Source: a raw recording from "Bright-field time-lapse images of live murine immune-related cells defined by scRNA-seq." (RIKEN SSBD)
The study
The depositors filmed single live mouse cells, then isolated them with an automated cell picker and profiled them by single-cell RNA sequencing, which gave each cell its type. One set covers three cell lines (T cell, leukemia, hematopoietic progenitor), the other primary blood CD4+ T, CD8+ T and B cells.

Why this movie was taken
It is one of many single-cell recordings in a collection pairing label-free images with sequencing-defined cell types; it was not chosen for an event. This cell was typed as the hematopoietic progenitor line; the three lines were apparently imaged as a mixture (inferred from the file name). Single panel, greyscale bright field, one focal plane, 20x objective, no reporter; brightness is optical contrast and depends on focus. 30 frames, 1 min apart, 0 to 29 min. The field is 32 x 32 µm, enlarged 4x to 0.08 µm per pixel, with fixed contrast and no frames dropped or averaged. The crop appears to be re-centred on the cell (inferred), so travel across the dish cannot be read. No treatment or control is recorded; medium, temperature and substrate are unknown.

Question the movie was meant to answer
No specific question is recorded; what do this cell's outline, size and internal texture look like over 29 min, and do they change?

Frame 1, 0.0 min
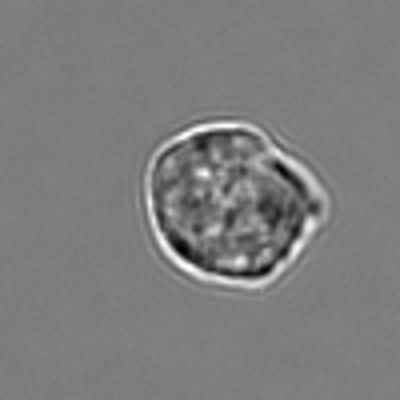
This is a single blood progenitor-line cell, a non-adherent type that divides and keeps its options open for later differentiation. In such cells a large nucleus typically fills most of the volume, and the thin cytoplasm around it holds mitochondria, vesicles and granules. Under the membrane, an actomyosin cortex pulls the cell toward a sphere. Where the cortex weakens or detaches, internal pressure can push out a bleb; where actin polymerises locally, the cell can extend a protrusion instead. With no label and no treatment, the recording can test only how stable outline, size and internal texture are over half an hour, in a cell whose identity comes from its later transcriptome.

At the start the cell is intact and about 13 by 14.5 µm, longest toward its pointed side. Its continuous, sharply refracting edge and richly granular interior are consistent with a living cell, though they do not prove viability. The cell is not a relaxed sphere: one side draws out into a blunt point with a small dark body at its tip, and the margin beside it is flattened to slightly concave, with a narrow granule-free slit just beneath. This polarity could be a short protrusion, a small bleb or an early uropod-like tail; one frame cannot separate them. I see no cleavage furrow, and no nuclear border can be traced confidently through the granules.

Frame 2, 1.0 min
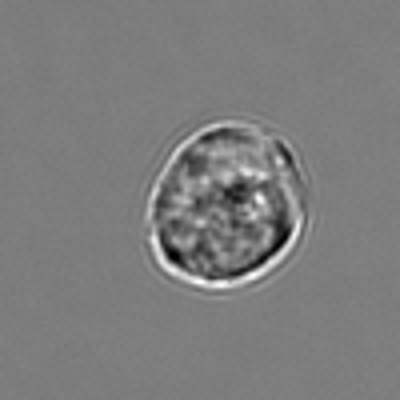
The cell remodels one side of its surface within a minute. The blunt point and its dark tip body are gone, and a shallow cap with a faint outer edge now lies over the formerly concave margin beside it, outside an inner line that continues the curve of the cell body. The body itself has rounded, but with the cap included the cell is still elongated, about 12 by 14 µm. This could be a broad bleb, with the inner line marking cortex left behind as membrane lifted away, or a thin actin-driven fold seen at an angle. Other cells leave such a cortex behind when they bleb, and prefer concave margins as bleb sites (Dictyostelium, PMC5532237). A bleb or a fold could form at this speed, and rotation of a loosely held cell could also hide the point and bring the cap into view.

The granules have rearranged too, with a dark cluster now near the middle, so individual ones cannot be matched across the minute. Organelle movement, rotation and a focus shift could all contribute. The loss of the point argues against a stable uropod, unless it has merely turned out of view.

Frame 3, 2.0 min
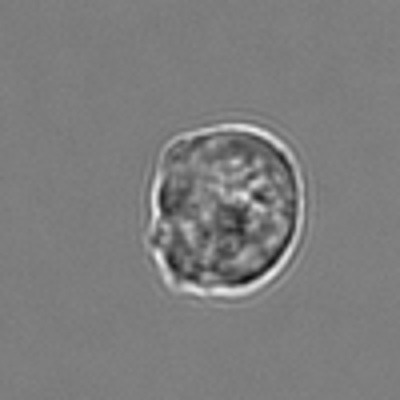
The cell has smoothed the side that carried the shallow cap, while the opposite side has become uneven. The cap and its inner line are gone within a minute, leaving an evenly curved margin. Opposite it, the cell now shows a low, rounded shoulder, a nub about 1 µm wide where the bright rim is interrupted, and a slight corner below. Overall size is little changed, at about 12 by 14 µm, so the cell is reshaping locally with no clear swelling or shrinkage.

In other cells, a bleb expands for about 10–30 s and its rebuilt cortex then draws it in over 1–2 min (PMC4632591). A cap seen in one frame only has lasted less than 2 min, so it fits a short-lived bleb, though a folding ruffle would also fit. The nub could be a small new bleb or a short actin-driven protrusion. Rolling of a loosely held cell could instead have moved the earlier features around. A dark patch still lies near the centre, but the surrounding granule pattern has changed too much to settle this.

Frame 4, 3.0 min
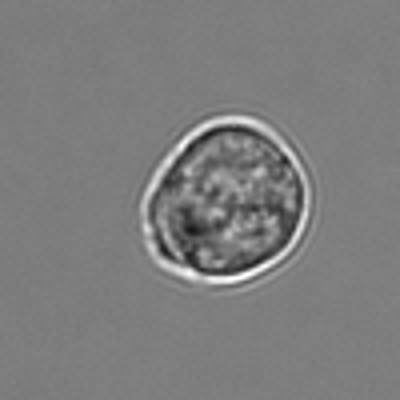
The cell smooths its uneven side and raises a shallow cap there. The shoulder and nub are gone within the minute. Where the nub and lower corner were, a crescent about 5 µm long and 1–1.5 µm deep now lies between the outer margin and an inner line that continues the curve of the cell body. The crescent has few granules, as expected of a broad bleb into which fluid enters before organelles, with the inner line probably the old cortex. A thin fold seen obliquely could look similar.

It resembles the cap at 1 min but sits on roughly the opposite side, so either the cell makes such caps repeatedly at different sites or it has rolled. The rest of the outline is now smooth but slightly flattened in places, at about 13.5 µm across, with no clear sign of a volume change. The dark patch now lies nearer the crescent, but the granules around it cannot be matched, so I cannot tell whether it moved or is a different structure.

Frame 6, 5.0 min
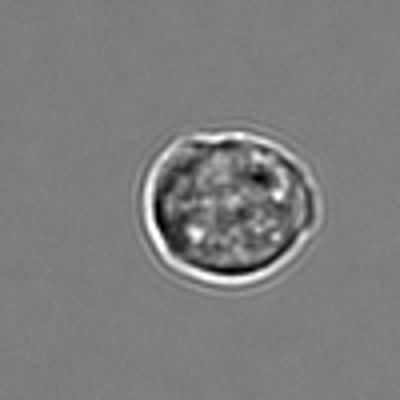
The cell is still cycling its surface: it smooths one cap away and raises another on roughly the opposite side. The earlier crescent is gone by 4 min, leaving a nearly even margin with only a slight taper opposite. By 5 min a cap about 4 µm long and 1 µm deep stands at that taper, again with an inner line continuing the body's curve and a small step at one edge. A shallow dent has also formed on an adjoining margin, perhaps from local cortical contraction or a neighbouring bulge.

Loss and reappearance within a minute or so fit repeated blebbing. However, a dark patch lies near the old crescent at 3 min, closer to the centre at 4 min and toward the new cap at 5 min. If it is one structure, the cell may be rolling and carrying a single cap around.

The cell is now about 14 by 12 µm, so it has changed shape without clear volume change. Bright spots about 1 µm across have appeared inside, possibly vesicles or lipid droplets coming into focus.

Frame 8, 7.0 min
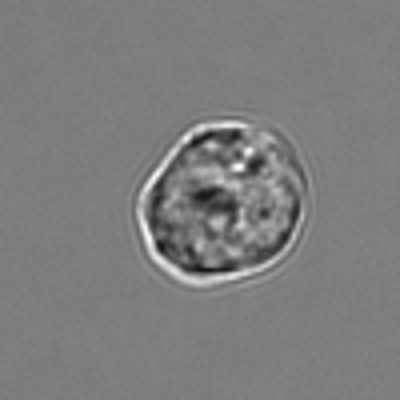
The cell replaces its small cap with a much broader bulge, then partly draws it in. By 6 min the cap is gone and a bulge about 8–9 µm wide spans the neighbouring margin, where the dent had been, with a notch at one end. Unlike the earlier clear crescents, it contains granules and a bright spot, so cytoplasm and organelles have entered it. Its edge refracts weakly while the opposite rim stays sharp, which suggests a thinner or gently sloping margin: perhaps a spreading actin-rich lamella, or a broad bleb tilted out of focus.

By 7 min the cell has restored a steep rim over part of this region, leaving about 7 µm of faint margin. Elsewhere it has flattened into straight sides meeting at blunt corners, probably from uneven cortical tension, and is drawn out to about 14.5 by 12 µm. Its projected area is the same at both times, so it has changed shape without visible swelling or shrinkage.

The main dark patch is central at 6 and 7 min, away from the bulge, so it gives less support to rolling with one fixed cap; granules still cannot be tracked reliably.

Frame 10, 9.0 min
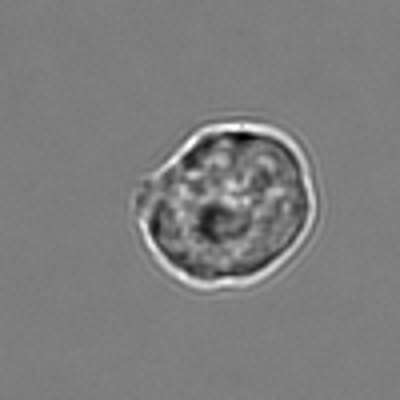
The cell rounds up almost completely, then breaks that symmetry again within a minute. By 8 min it has drawn in the faint bulge and evened out most of its corners into a nearly circular outline of about 12 by 13 µm, as expected if cortical tension briefly becomes more uniform. By 9 min it has pushed out a nub about 3.5 µm wide and 1–1.5 µm deep, roughly opposite the former bulge. The bright rim is interrupted there and small dark granules lie inside, so this is probably a small bleb already entered by cytoplasm, or a short actin-rich ruffle. The adjoining margin has flattened to slightly concave, and shallow dents mark the margin elsewhere, suggesting uneven contraction.

This resembles the point and hollow seen at 0 min, so the cell seems to revisit similar shapes. A single cap carried by rolling would have to lie face-on at 8 min, which is possible but less simple. The central dark patch now looks like a partial ring about 4 µm across; organelle movement, rotation or focus could explain that.

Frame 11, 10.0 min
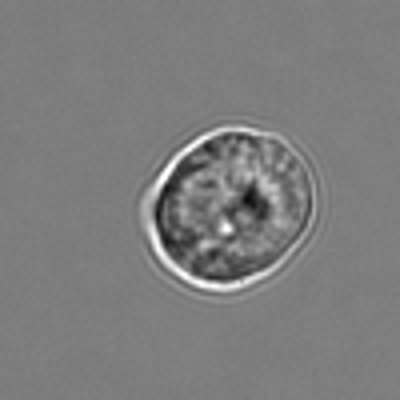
The cell draws in most of its nub and loosens the opposite side into a broad, low bulge. Where the nub stood, only a faint, shallow swelling about 3 µm long remains outside a dark inner margin, and it no longer contains distinct granules. This fits a bleb being retracted as cortex rebuilds beneath it, or a ruffle folding down. The hollow beside it has filled out, so the local contraction has probably relaxed.

Across the cell, a small notch now marks one end of a gently bulging margin about 8 µm wide. Its rim refracts weakly and granules lie within it, much like the bulge at 6 min, so a thin lamella or an organelle-filled bleb remains possible. The cell stays about 13 µm across, with no clear volume change.

The dark patch lies about 3 µm nearer the bulge, and a bright spot about 1 µm wide has appeared near the centre. Flow toward the bulge, rolling or a focus shift could explain this.

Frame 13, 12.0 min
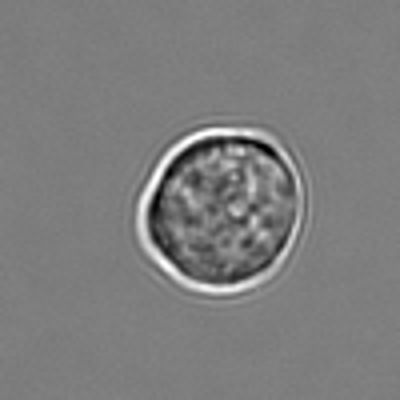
The cell evens out its surface, then bulges weakly again at a site it used before. By 11 min it has drawn in the last of the nub and absorbed the broad bulge opposite, losing the notch and leaving only a slight dent. By 12 min it has pushed out a low, blunt corner where the nub stood, between flattened margins, and a slight shoulder farther round. With no separate inner line visible, the corner probably reflects uneven cortical tension more than a fresh bleb. A locally weak cortex could favour this site, but rolling remains possible.

The dark patch returns to the centre at 11 min, moving relative to a nearby bright spot, so in-plane turning alone does not explain it. At 12 min the patch is gone, replaced by fine granules and a central bright spot. The rim broadens simultaneously, so a height or focus shift could explain both; organelle dispersal is not established. The cell stays about 13 µm across, with no clear volume change.

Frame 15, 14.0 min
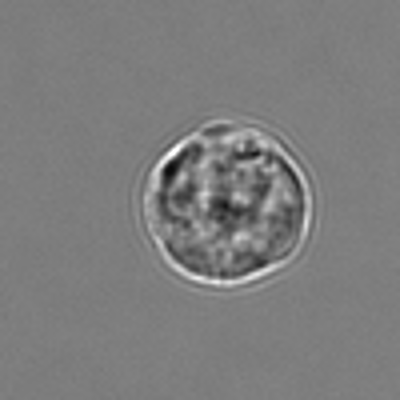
The cell replaces its blunt corner with smaller surface changes, then raises a new cap. By 13 min the corner is gone, leaving a short flattened segment, about 3.5 µm long, where the rim refracts weakly. By 14 min much of that segment has a distinct rim again. The cell now carries a granule-poor cap, about 3 µm wide and 1 µm deep, more than a third of the way round the cell from that segment, with an inner line between it and the granular interior. This again fits a young bleb filled mainly with fluid, though a small fold remains possible. Between the two sites, a faint band about 4 µm long lies outside a dark inner edge, perhaps a second broad, shallow bleb or a thin lamella. A slight dent opposite suggests local contraction.

The rim thins again by 13 min, yet the central dark patch is still missing and reappears only at 14 min. A simple focus shift, read from rim width, therefore does not account for the patch; organelle movement or rolling may contribute. At about 13 µm across, the cell shows no clear volume change.

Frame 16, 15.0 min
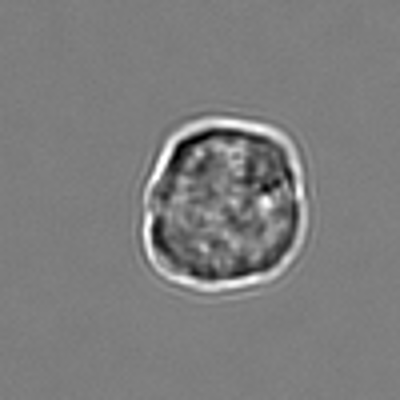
The cell draws in its new cap within a minute and pulls its outline into flattened sides with blunt corners. A continuous, steep rim now crosses the cap site, fitting a short-lived bleb whose cortex has rebuilt, though a fold turning out of view would look similar. The faint band beside it has shrunk to a weakly refracting gap about 2 µm long, with a small dark granule just inside. This may be a remnant of the shallow bulge or a small new one. A flattened to slightly concave margin leads up to this gap, and the flanking sides are straighter, probably because cortical tension is uneven.

The central dark patch has vanished again as the rim broadened. Height or focus could cause both, but the patch was also missing beneath a thin rim at 13 min, so organelle movement or rolling remains as likely. Two dark granules beside a bright body about 1 µm wide now stand out near the opposite margin, perhaps brought into focus. The cell measures roughly 13.5 by 14.5 µm; the broader rim prevents reading this as swelling.

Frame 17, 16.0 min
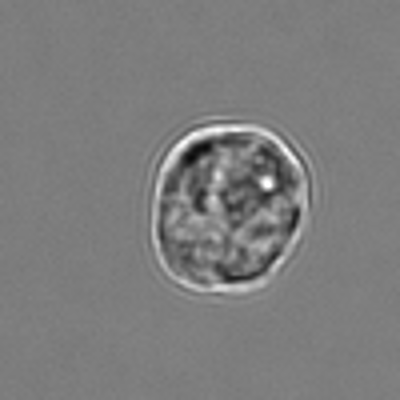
The cell smooths the side that carried the weak gap and shifts its irregularity to the opposite side. A continuous, evenly curved rim now crosses the gap and its concave approach, as expected if the cortex has rebuilt there and local contraction has relaxed. Opposite, the cell bulges into a low, blunt corner with about 3–4 µm of weakly refracting margin, next to a flattened side about 5 µm long. Uneven cortical tension could produce both, with a thin lamella or shallow bleb at the corner. No clear inner line marks a separate cap, and rolling could also have exchanged the sides.

The bright body near the corner persists, probably the same vesicle or lipid droplet, about 1.5 µm from its earlier place, but its two dark neighbours are no longer distinct. Coarser dark patches lie around the centre as the rim thins, but the compact central patch has not returned, so focus and organelle rearrangement cannot be separated. The cell measures about 12 by 14 µm; the thinner rim prevents reading its smaller area as shrinkage.

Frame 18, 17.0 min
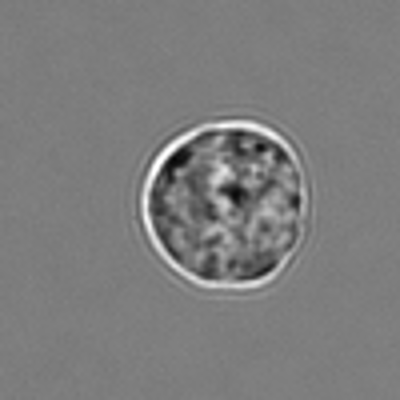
The cell relaxes toward a rounder shape while keeping a weakly refracting stretch of margin. The blunt corner has been drawn in and the opposite side has bowed outward, bringing the outline from about 12 by 14 µm to roughly 13 by 13.5 µm. This fits more even cortical tension redistributing cytoplasm, without clear swelling. About 5 µm of faint margin remains below the old corner, ending in a slight dent beside the shortened flat side. It could be a thin lamella or a shallow bleb, but no separate inner line shows.

A dark patch beneath the opposite rim keeps roughly its place, as does the flattened side, so a large roll is unlikely this minute. The bright body is gone as a distinct spot, probably out of focus or reversed in contrast, so its loss does not show fusion or release. A compact dark patch about 2 µm wide returns near the centre with no change in rim width, so a focus shift read from the rim does not explain its return; organelle movement may contribute.

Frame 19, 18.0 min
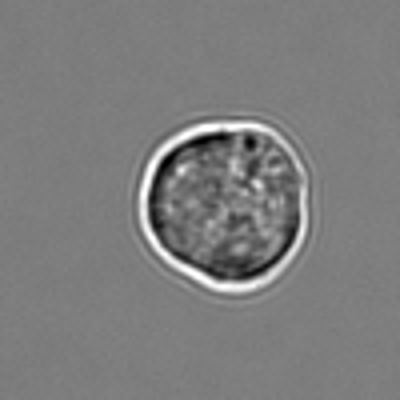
The cell tightens one stretch of its surface while loosening the neighbouring one. The margin that was weakly refracting at 17 min now has a distinct rim, and the flattened side below it has rounded out, as expected if the cortex there has firmed and tension evened. The adjoining margin is now thin and weakly refracting for about 5 µm, ending in a small step, probably a low bulge or thin lamella; no separate inner line marks a young bleb. Elsewhere, a flattened to slightly concave stretch about 4 µm long suggests fresh local contraction.

A dark granule beneath the rim, probably the same one as before, lies only about 1 µm from its earlier place, while the faint margin has shifted several micrometres, so simple in-plane turning does not explain both.

The central dark patch gives way to finer granules as the rim broadens, as at 12 and 15 min. Height or focus may explain part of this, but the patch has also been missing beneath a thin rim, so organelle dispersal or rolling is not excluded. The broad rim prevents reading the roughly 13.5 µm outline as swelling.

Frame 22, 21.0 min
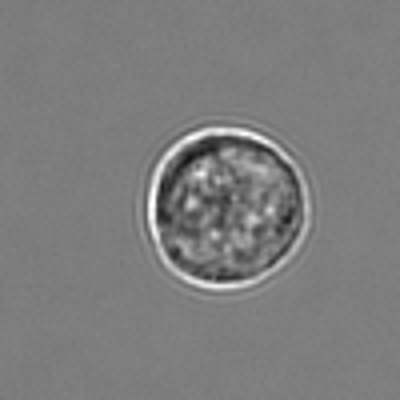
The cell raises a broad bulge and draws it back, while its outline stays close to a circle. By 19 min the earlier step has smoothed, and a granule-containing cap about 7 µm wide and 2 µm deep has formed beside the formerly concave stretch. A dark inner line and a rim notch at one end fit a bleb beyond the old cortex, already entered by cytoplasm. Local contraction next door may have raised the pressure, though a tilted fold is possible. The notch sits close to the old corner, so a large in-plane turn is unlikely.

By 20 min that side is smooth, probably through cortex reassembly, while the opposite side tapers bluntly over dark granules. By 21 min this taper has relaxed, leaving a slightly flattened outline about 13 µm across, its axes equal within a few percent. A dark arc beneath the margin beside it could mark a shallow fold or an optical fringe.

The rim thins from 18 to 21 min without a compact central patch returning, so the patch does not simply follow focus. Bright spots stand out instead, but neither new vesicles nor shrinkage is established.

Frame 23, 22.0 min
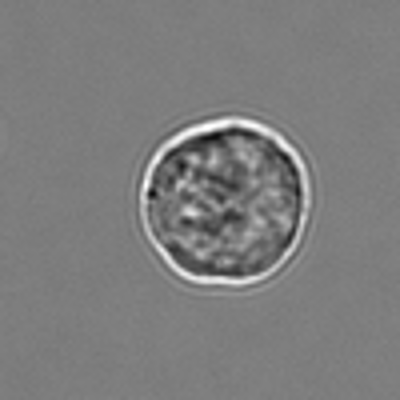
The cell keeps a nearly circular outline, about 13 by 13.5 µm, but gathers it into gentle corners and flattened sides without raising a distinct cap. A blunt corner has formed between two straightened margins, with a shallow dent along one of them, and the opposite side is flattened to slightly concave. The rim stays continuous and no inner line separates membrane from cell body, so this is better explained by uneven cortical contraction than by a fresh bleb. The former taper has rounded out further, and its dark granules are no longer distinct. Since 17 min the cell has stayed rounder and changed its outline less per minute than before, as if cortical tension were more even.

The dark arc seen at 21 min has largely broken up, and granules now lie in that zone, including one against the rim. Organelles may have moved into a shallow bulge there, but a fading optical fringe would look similar.

Inside, several bright spots have given way to short dark streaks near the centre. These could be elongated organelles such as mitochondria, though a focus change could reverse their contrast. The slightly larger outline is too small a difference to establish swelling.

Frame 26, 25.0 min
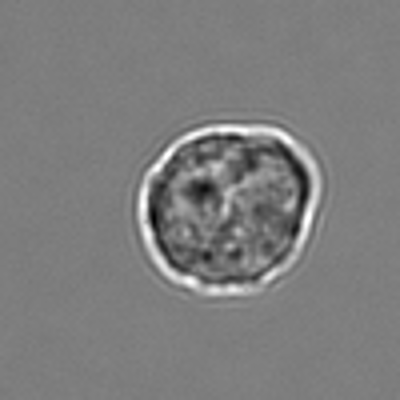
The cell leaves its calm, round interval and deforms strongly again, moving from a point to a cap to several low bulges. By 23 min it has lengthened to about 14.5 by 12.5 µm and sharpened the earlier corner into a small point with a dark tip body beside a flattened-to-concave margin, closely resembling its shape at 0 min. Local contraction probably squeezed out a small bleb or protrusion. By 24 min the point has flattened, a new step marks another margin, and roughly opposite the old point a cap about 5–6 µm wide lies over an inner line lined with dark granules, as expected of a broad bleb with organelles still held behind the old cortex.

By 25 min that cap is gone. A low bulge about 6 µm wide, bounded by two steps, occupies the neighbouring margin, and a rounded shoulder stands elsewhere, so cortical weakness or contraction seems distributed.

A compact dark patch is now clear although the rim is at its broadest so far, so its visibility is not set by focus alone. A curved bright line borders finer texture, possibly a nuclear fold, but this is unproven. The broader rim makes the roughly 13 by 14.5 µm outline unreliable as evidence of swelling.

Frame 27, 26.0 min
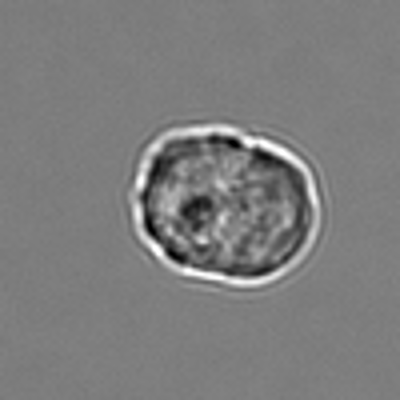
The cell draws in its low bulge and contracts two roughly opposite sides, changing from about 14.5 by 13 µm to a more oval 15 by 12 µm. The former two-step bulge is now a flattened to slightly concave margin. Opposite it, a shallow dent already present at 25 min has sharpened into a notch, and the shoulder beyond has straightened. Local cortical contraction could produce both; the notch is too shallow and one-sided to call a cleavage furrow.

At one end of the oval, the rim has thinned over a narrow crescent about 5 µm long, with dark lines just inside. Cytoplasm squeezed that way may be raising a shallow bleb, though a fold would look similar.

The compact dark patch persists, now lobed and about 2 µm nearer the flattened side, so it is probably one organelle cluster or body. The curved bright line has broken into separate spots, which gives no further support to a nuclear fold.

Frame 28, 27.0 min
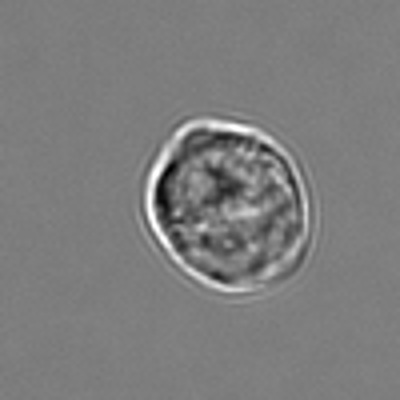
The cell gives up its squeezed oval and raises a broad, shallow cap near the end where its rim had thinned a minute earlier. The cap is about 5–6 µm long and roughly 1 µm deep, with a faint outer edge outside a brighter inner line that continues the body's curve and few distinct granules between them. This fits membrane lifting from the old cortex as squeezed cytoplasm presses outward, supporting the suspected bleb, though a thin fold remains possible. The notch has smoothed out, so that contraction was transient and not the start of cleavage. At the other end, a blunt corner with a flattened flank suggests renewed uneven tension.

The long axis, the weak-rim region and the dark patch have all shifted in the same rotational sense, by roughly 45–90°, so a partial turn may contribute. The interior granules do not match at any common angle, and the new cap alone would swing the long axis, so local reshaping could do much of this without a turn. The patch is now branched and more diffuse, which favours a loose organelle cluster over one compact body, although tilt or focus could also alter it. At roughly 14–15 by 12.5 µm, the cell shows no clear volume change.

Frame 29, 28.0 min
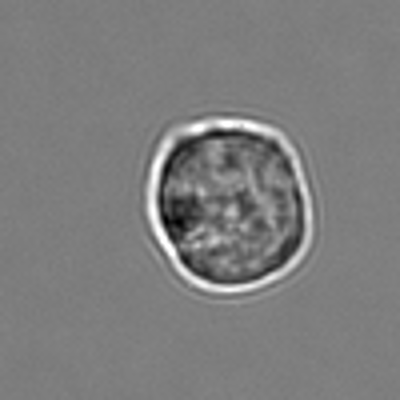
The cell firms up the margin that carried the cap and evens out its oval into a blunt-cornered outline of about 13 by 14 µm. A continuous, steep rim now crosses the cap site, while a granule-poor crescent and a faint inner line remain just beneath it. The outer margin has moved in only slightly, so the cell has probably rebuilt cortex near the displaced membrane while the old cortex fades, instead of fully withdrawing the bleb. A fold changing tilt could look similar.

Elsewhere, the former blunt corner has broadened into a low shoulder, and a second corner has formed across the intervening side. A slight inward dent has appeared on another margin, probably where local contraction is squeezing cytoplasm toward these shoulders.

The central branched patch has gone and a dark patch about 3 µm wide now lies against the margin above the dent, where a thinner dark band lay before. Organelles may have gathered there, but the broader rim suggests that height or focus also changed, so neither this movement nor a volume change is established.

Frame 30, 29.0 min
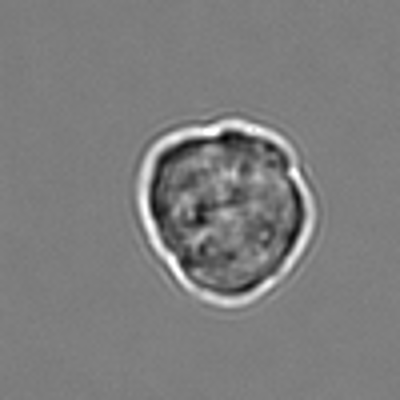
The cell raises a new low bulge and pulls in the site of its previous cap. Two notches now bound a lobe about 6–7 µm wide, with small dark granules inside. It is probably a broad bleb already entered by cytoplasm, squeezed up between contracted cortex, though a ruffle is possible. At the former cap, the granule-poor crescent and inner line are gone and the margin is flattened to slightly concave, as expected if rebuilt cortex is contracting. The dent on the opposite flank keeps its place, arguing against a large in-plane turn.

The dark patch by the margin gives way to a branched one about 1.5 µm farther in, perhaps the same organelle cluster. The outline measures about 14 by 15 µm, but flattening or focus could enlarge it without swelling.

Over 29 min the cell repeatedly reshapes locally and recovers, without dividing, fragmenting or holding a lasting polarity. This fits reversible cortical remodelling, with unresolved rolling; the trigger and cell health remain untested.

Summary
The cell, later typed by its transcriptome as a blood progenitor line, behaves like a soft body under a contractile actomyosin shell. Cortical tension pulls it toward a sphere. Where the shell weakens or neighbouring cortex contracts, internal pressure probably pushes membrane outward until cortex rebuilds beneath it. The cell starts with a blunt point (0 min), then raises granule-poor caps (1, 3, 5 and 14 min), each gone by the next minute's frame. Broader, granule-containing bulges appear at 6–7, 10 and 19 min. From 17 to 22 min it is calmest and nearly circular, with small changes at its margin. At 23 min strong deformation returns: a point beside a concave margin, then caps at 24 and 27 min, an oval with a shallow notch at 26 min, and a two-notched lobe at 29 min. The cell neither divides nor fragments, and no front or tail lasts. Cap lifetimes under 2 min fit blebs, which elsewhere expand for 10–30 s and retract over 1–2 min (PMC4632591), but folding ruffles, rolling and unlabelled cortex leave that mechanism inferred.

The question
The movie answers this partly. Outline is answered clearly: the cell stays compact but changes shape, strongly at 0–10 and 23–29 min and only gently at 17–22 min. In one leukemia-line cell from the same dataset the outline stays almost circular and changes about three times less per minute, so the changes here are not simply an effect of this imaging. Size shows no established trend: the mean diameter along the rim stays 12.6–13.8 µm, with axes of about 12–15 µm. The largest outlines (25, 26 and 29 min) come with a broad rim, so flattening or focus could produce them, and one plane cannot give volume. Internal texture stays granular, but its pattern changes so much each minute that in most intervals it matches the next frame no better than a distant one, even after allowing for an in-plane turn. In-plane turning alone therefore cannot explain it; organelle movement, rolling and focus cannot be separated, and no nuclear border is reliably traceable.

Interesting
1. The cell repeats a point beside a flattened-to-concave margin (0 and 23 min; similar at 9 min). Local contraction may squeeze out membrane, perhaps at a persistently weak cortical site; concave margins are favoured bleb sites in Dictyostelium (PMC5532237). The recurrence is fairly certain, the cause is not. Filming myosin and F-actin reporters with a surface mark at second-scale intervals, with and without myosin inhibition, would test this and reveal rolling.

2. The cell makes clear caps (3, 14 min) and granule-filled bulges (6–7, 19, 29 min). These may be early and late stages of one bleb, or blebs and actin-rich lamellae. They need not be progenitor-specific: in one T-line cell of the dataset, similar caps come and go while a bright inclusion stays on the same side, so such caps can form without rolling. Confidence in the mechanism here is low at one-minute sampling. Membrane and F-actin labels should show whether actin arrives after expansion or drives it.

3. A central dark patch comes and goes: present at 4–11, 14, 17 and 25–27 min, missing or faint at 12–13 and 18–23 min. It fades as the rim broadens at 12, 15 and 18 min, but is also missing beneath a thin rim at 13 and 20–21 min and clear beneath a broad one at 25 min. Across the movie, rim width does not predict it, so focus alone is a poor explanation and organelle-cluster movement or rolling may contribute. Confidence is moderate that focus is not the whole cause, low on what is. Z-stacks with mitochondrial and nuclear dyes would separate them.

